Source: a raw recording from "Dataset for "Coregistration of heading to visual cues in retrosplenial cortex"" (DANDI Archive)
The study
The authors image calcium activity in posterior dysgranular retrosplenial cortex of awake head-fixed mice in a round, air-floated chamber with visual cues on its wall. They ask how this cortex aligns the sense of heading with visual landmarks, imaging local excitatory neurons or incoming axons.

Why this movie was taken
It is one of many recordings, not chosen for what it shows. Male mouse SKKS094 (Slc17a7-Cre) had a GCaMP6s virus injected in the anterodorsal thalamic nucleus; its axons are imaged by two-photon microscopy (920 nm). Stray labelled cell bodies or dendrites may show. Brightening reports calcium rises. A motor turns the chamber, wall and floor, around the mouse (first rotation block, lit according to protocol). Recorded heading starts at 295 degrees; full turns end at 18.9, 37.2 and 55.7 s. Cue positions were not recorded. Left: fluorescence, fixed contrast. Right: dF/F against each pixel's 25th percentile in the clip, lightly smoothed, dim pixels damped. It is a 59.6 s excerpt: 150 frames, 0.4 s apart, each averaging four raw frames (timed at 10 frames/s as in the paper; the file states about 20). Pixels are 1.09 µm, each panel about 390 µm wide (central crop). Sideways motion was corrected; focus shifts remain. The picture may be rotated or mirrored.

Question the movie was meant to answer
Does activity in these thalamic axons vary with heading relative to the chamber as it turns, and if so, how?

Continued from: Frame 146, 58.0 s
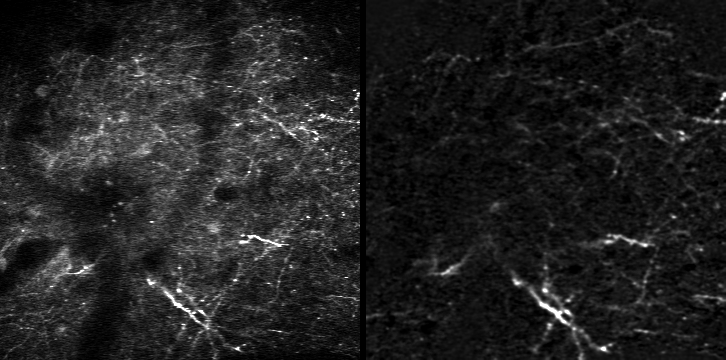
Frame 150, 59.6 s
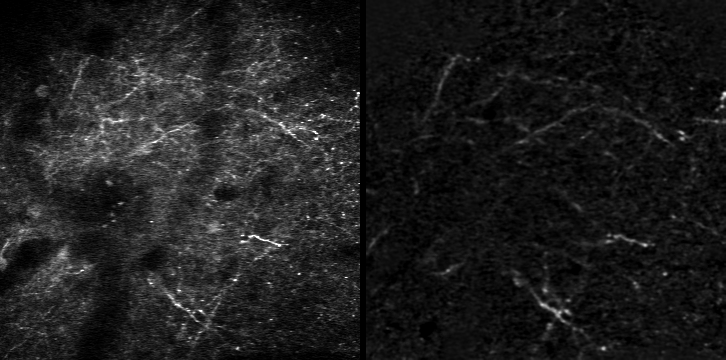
Calcium probably falls in the thick low process while other neurites take up calcium briefly in the upper field. The low process and its side branches dim along the same paths from 58.0 to 59.6 s, and the kinked segment fades more slowly, a pace that suits GCaMP6s decay. A thin beaded fibre below that segment is almost gone by 58.8 s.

At 58.8 s a steep fibre, a branched one, a long oblique one and an edge process beside a dark profile brighten together, then fade in place. The main dark profiles hold, so shared spiking is plausible. Yet the oblique fibre's middle appears to join the beaded axon in an arch as its lower part weakens, so slight drift contributes.

The chamber has turned about 75 degrees past its third full turn. Near this heading I noted fading, then a steep beaded fibre brightening, then near quiet on earlier turns, so most neurites do not repeat. The beaded fibre at the field edge is an exception: it stays raised here, as it was near this heading at 39.2 to 41.2 s, but it was also raised at 31.2 and 47.2 to 48.8 s, roughly half a turn away, and not in the first turn. The clip hints at heading dependence in a few processes without establishing it.

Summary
Anterodorsal thalamic axons bring head-direction signals to retrosplenial cortex, where GCaMP6s reports calcium entering during spiking. Here, groups of neurites brightened within 0.4 to 1.2 s and usually fell to half in about one second, in line with GCaMP6s decay of roughly 0.5 to 1.8 s in mouse cortex [PMC4177405]. Surges came at 0.8 to 2.4, 9.6, 18.0, 20.4, around 23, from 34.8 to 37.2, around 42 to 43, at 50 to 51 and at 54.8 s, with near-quiet gaps between some of them.

The tissue stayed in place: dark profiles, static boutons and an oblique beaded axon held across every swap. Only small shifts are supported, mainly near 18 s and after 56 s, so the swaps are whole neurites becoming active. Many returned along the same paths. Long, branching processes may be stray dendrites, but some could be thalamic axons.

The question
The movie answers it only partly: activity varies strongly during rotation, but dependence on heading is not established. Most groups that returned did so at different headings. The crossing set was strong near 295, 40 and 250 degrees, the loops near 315 and 190, the upward-forked junction near 340, 285 and 210, and the upper forked process at 94, 218, 29 and 116.

There are hints of heading dependence. Across the field, the three turns resembled each other slightly more at matching headings than at shifted ones (mean correlation 0.05 against about -0.01), but two of the three pairs of turns matched better when offset by 15 to 30 degrees, and another recording from this mouse did not show it. A small edge junction flashed at 194 to 225 degrees on all three turns, but also at 339 and 21. The low process and kinked segment were bright near 325 to 340 on three of four passes, and also elsewhere. A beaded, axon-like edge fibre was raised near 320 to 15 degrees on the last three passes, not the first. These were picked from many, over only three turns, and arousal or movement locked to rotation could produce them.

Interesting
1. The beaded edge fibre was raised near 20.8, 31.2, 40.0, 47.6 and 58.0 s, alternating between headings roughly half a turn apart. It might follow two similar-looking sides of the chamber, or fire about every 9 s regardless of heading. My confidence is low. Measuring it over the full session, in darkness and at other rotation speeds would separate these.

2. At 5.2 to 6.0 s the upper labelled cell brightened together with a process reaching it, so this pair may be one neuron. The central cell that the diagonal process meets did not clearly brighten with it, so that contact may be mere overlap. A retrosplenial cell infected through its axon in the thalamus is a guess; such cells sit mainly in deep layer 6 of the granular area [PMC10932540], so local spread of virus is an alternative. A depth stack and histology would test it.

3. The set of 34.0 s returned almost unchanged at 54.8 s, and the loops of 0.8 to 1.6 s at 50 to 51 s. Each probably marks one neuron or a co-active group, firing again at a heading 45 to 125 degrees away. Tracing them through depth, with pupil and locomotion recording, would show whether arousal or movement drives them.

